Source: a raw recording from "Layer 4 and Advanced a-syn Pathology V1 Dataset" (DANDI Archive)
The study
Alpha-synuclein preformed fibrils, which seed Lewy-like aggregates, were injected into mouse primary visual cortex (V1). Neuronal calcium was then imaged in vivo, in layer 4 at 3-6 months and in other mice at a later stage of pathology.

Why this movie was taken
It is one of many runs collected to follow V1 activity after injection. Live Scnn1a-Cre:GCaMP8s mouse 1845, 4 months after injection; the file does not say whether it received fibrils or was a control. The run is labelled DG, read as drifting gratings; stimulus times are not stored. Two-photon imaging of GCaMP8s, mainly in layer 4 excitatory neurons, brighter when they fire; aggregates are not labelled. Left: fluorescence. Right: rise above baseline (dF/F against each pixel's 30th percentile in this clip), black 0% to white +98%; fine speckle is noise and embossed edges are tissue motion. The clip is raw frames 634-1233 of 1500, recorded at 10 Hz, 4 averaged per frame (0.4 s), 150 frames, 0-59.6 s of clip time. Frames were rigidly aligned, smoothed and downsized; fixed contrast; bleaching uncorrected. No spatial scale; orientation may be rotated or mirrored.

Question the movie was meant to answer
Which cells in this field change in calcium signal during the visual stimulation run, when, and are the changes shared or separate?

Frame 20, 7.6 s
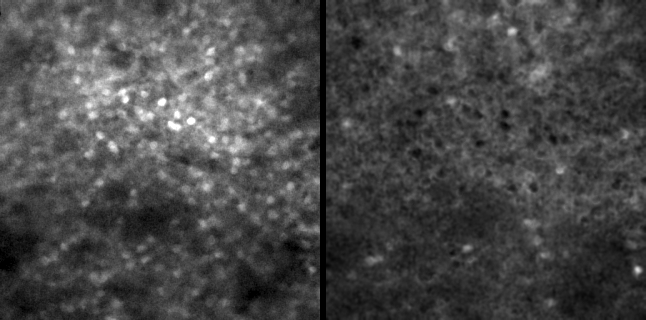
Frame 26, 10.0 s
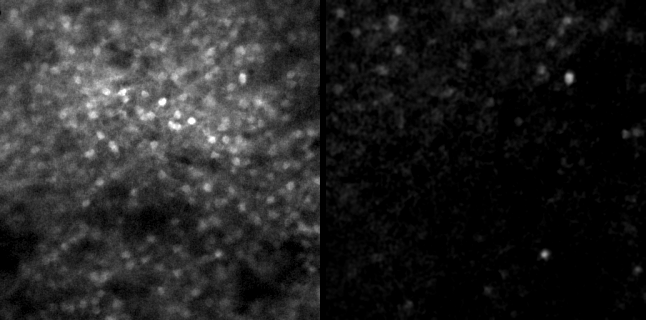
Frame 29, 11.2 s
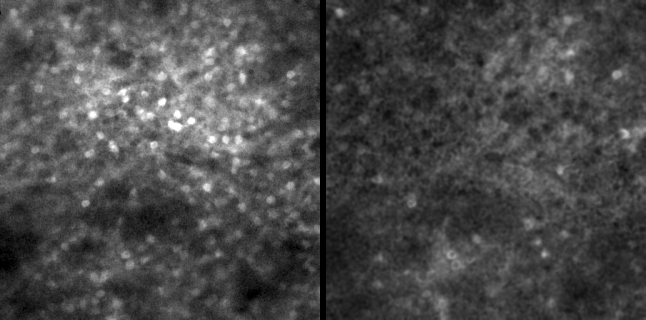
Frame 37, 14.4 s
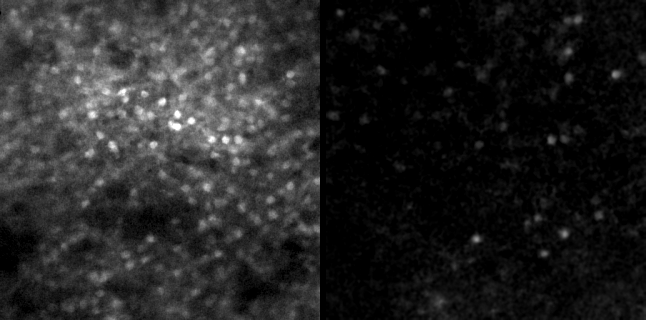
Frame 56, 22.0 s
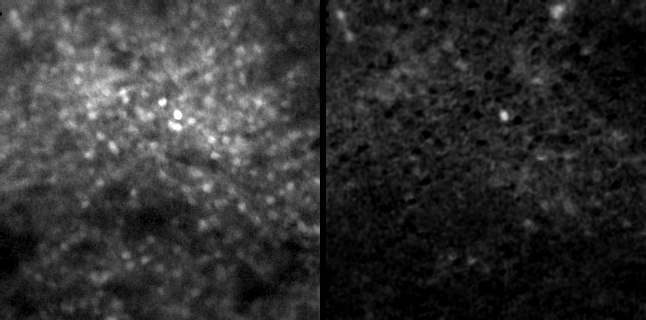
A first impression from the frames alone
A repeatedly active neuron later becomes one of the darkest somata in the field. Seen: a soma at this position stands out at 1.6-4.8 s, 23.6-25.2 s and 33.2-35.6 s. From 44.0 to 57.6 s a sharp dark hole occupies the same place (44.0, 45.6, 49.2, 55.6, 56.0, 57.6 s), while tissue around it is raised. A dark mark is also there at 28.8 s, after its second bout. Inference: the cell probably goes from frequent firing to silence, through tuning, adaptation or inhibition. Its baseline may also be lifted by its own earlier activity, so silence reads as below baseline. A lasting focus shift is the main alternative. The notes treat holes as cells that gain less than neuropil, but do not link this one to a formerly active cell.

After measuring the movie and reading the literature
A busy neuron falls quiet mid-recording
A visual-cortex neuron with three strong bouts of activity in the first 37 seconds was quiet for about 18 seconds from 41 s, as were many of the cells that had fired with it, and its later 'dark hole' mostly reflects a baseline set by its own earlier activity.

Tests that could not be run come first: tuning needs stimulus times, pathology needs the treatment, and longer silence needs the raw frames outside this clip. The cause of the silence is therefore inferred.

What is seen: one neuron of 284 has three strong bouts, at 0.8-6, 22.8-26 and 32.8-36.8 s, then 45 quiet frames, about 41.2-58.8 s. Its raw fluorescence falls from about 850-870 in bouts and about 640 between the first ones to 494, while the surrounding neuropil stays near 390. It has the largest late fall and the deepest late hole in the field.

It is not an evident optical fault. Sharpness is steady, residual motion is at most half a pixel and 37 neighbours do not change. Fifty-four brightness-matched somata do not fade. The drop survives other region sizes, neuropil weights and small shifts. Averaging four frames and rigid alignment could not create a fall in one soma only. Saturation can only hide bout height. The clip and its percentile baseline do, however, make the hole: 554 is the reference, set while the neuron was raised. With a late reference it rises 26% when neuropil rises 33%, as a silent soma under haze would. The excerpt, 600 of 1500 frames, also means that we cannot say whether the neuron recovered.

This account of the hole is shown for this neuron only. In other movies 14 of 17 strongly fallen somata end below their baseline, but only 4 of 17 are among the deepest holes.

The silence is largely shared. Of the 15 cells that best follow the neuron early, 8 respond late at 0.3 or less of their early level, against 10 of 284 in the whole field. Few seed cells, 1.4%, have partners that fall so far. Meanwhile 55 of 284 cells are raised late, so the field has not gone quiet. A drive shared by these cells that did not return is the simplest reading.

Evidence against it: 6 of 15 partners keep a ratio of 0.5-0.85 and one exceeds its early level; only 5 of 15 joined the third bout; and the test of whether whole-population patterns return cannot discriminate. The neuron's own quiet level also halved, while 13 of 15 partners kept at least three quarters of theirs. Some loss of its own sustained firing is possible, though two other somata fell further.

Strong late falls occur in 3 of 5 other movies. No paper for this dataset was found. The nearest work opened is PMC11015011, on co-active and inactivated groups under gratings; tuned layer 4 responses and misleading negative signals are also in print. Little is left as new.

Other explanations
Cell-specific loss of sustained firing (adaptation or inhibition): about 25%, possibly on top of the shared drive. For: quiet ratio 0.50, lower than all 15 partners (0.67-1.50). Against: two other somata of 284 show a larger quiet-level fall, at (13,13) and (218,254); residual activity between bouts could lift the early level. Active inhibition has no direct support.
Focus shift: about 3%. Sharpness 0.198-0.207 before and 0.2055 late, residual shift at most 0.5 px, 37 neighbours' median change +0.014. No depth stack exists, so a tiny axial shift is not excluded.
Bleaching: about 1%. 54 brightness-matched somata have median quiet-level change +0.006.
Fibril pathology: untestable; treatment unknown, aggregates unlabelled.
Selection: the most changed cell of about 300 will look extreme, though it lies well outside this field's distribution.

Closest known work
Nearest: PMC11015011 (opened in passages), mouse V1 groups co-activated by gratings alongside cells selectively inactivated with faster calcium decay. Same: scattered co-active cells while others are quiet. Differs: known stimuli and repeated trials; here neither, and no sign of active inactivation. What is left as new: only one cell's halved quiet level, with no cause shown.
PMC7092962 (opened in passages): about 90% of layer 4 cells respond to gratings; weakly driven cells can show negative dF/F from vessel shadowing. Differs: here the cell's own earlier activity and a percentile baseline suffice.
PMC6971207 (opened in passages): Scnn1a layer 4 responses to a familiar grating adapt within a block. Differs: population averages over days, known stimuli.
PMC8643497 (opened in passages): cortical activity in a fibril-seeded mouse nine months after striatal injection. The passages read do not describe within-run silencing.
PMC8376248 (abstract opening only): stable and transient layer 2/3 ensembles over weeks.

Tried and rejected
Rejected as causes: focus and motion, bleaching, neuropil rise alone, ROI and neuropil-weight choice.
Withdrawn from my first version: the claim that the group's population pattern 'did not recur', as support for lost drive. The test does not discriminate: any 4-s pattern's best match at least 8 s away is only 0.26 in the median (5th-95th percentile 0.14-0.42). Early windows reach -0.03 to 0.23 late, so it leans the same way but is weak. The 0.6-0.8 inside the bouts was circular. Also withdrawn: the hand-picked seven partners, replaced by all 15, and the statement that holes in general mark recently active cells.
Time-reversed change (early-silent, late-active below -0.2): 0 here, 3 in rec_16239358, 0 in the other four. Field matching to the mouse's other movies failed.

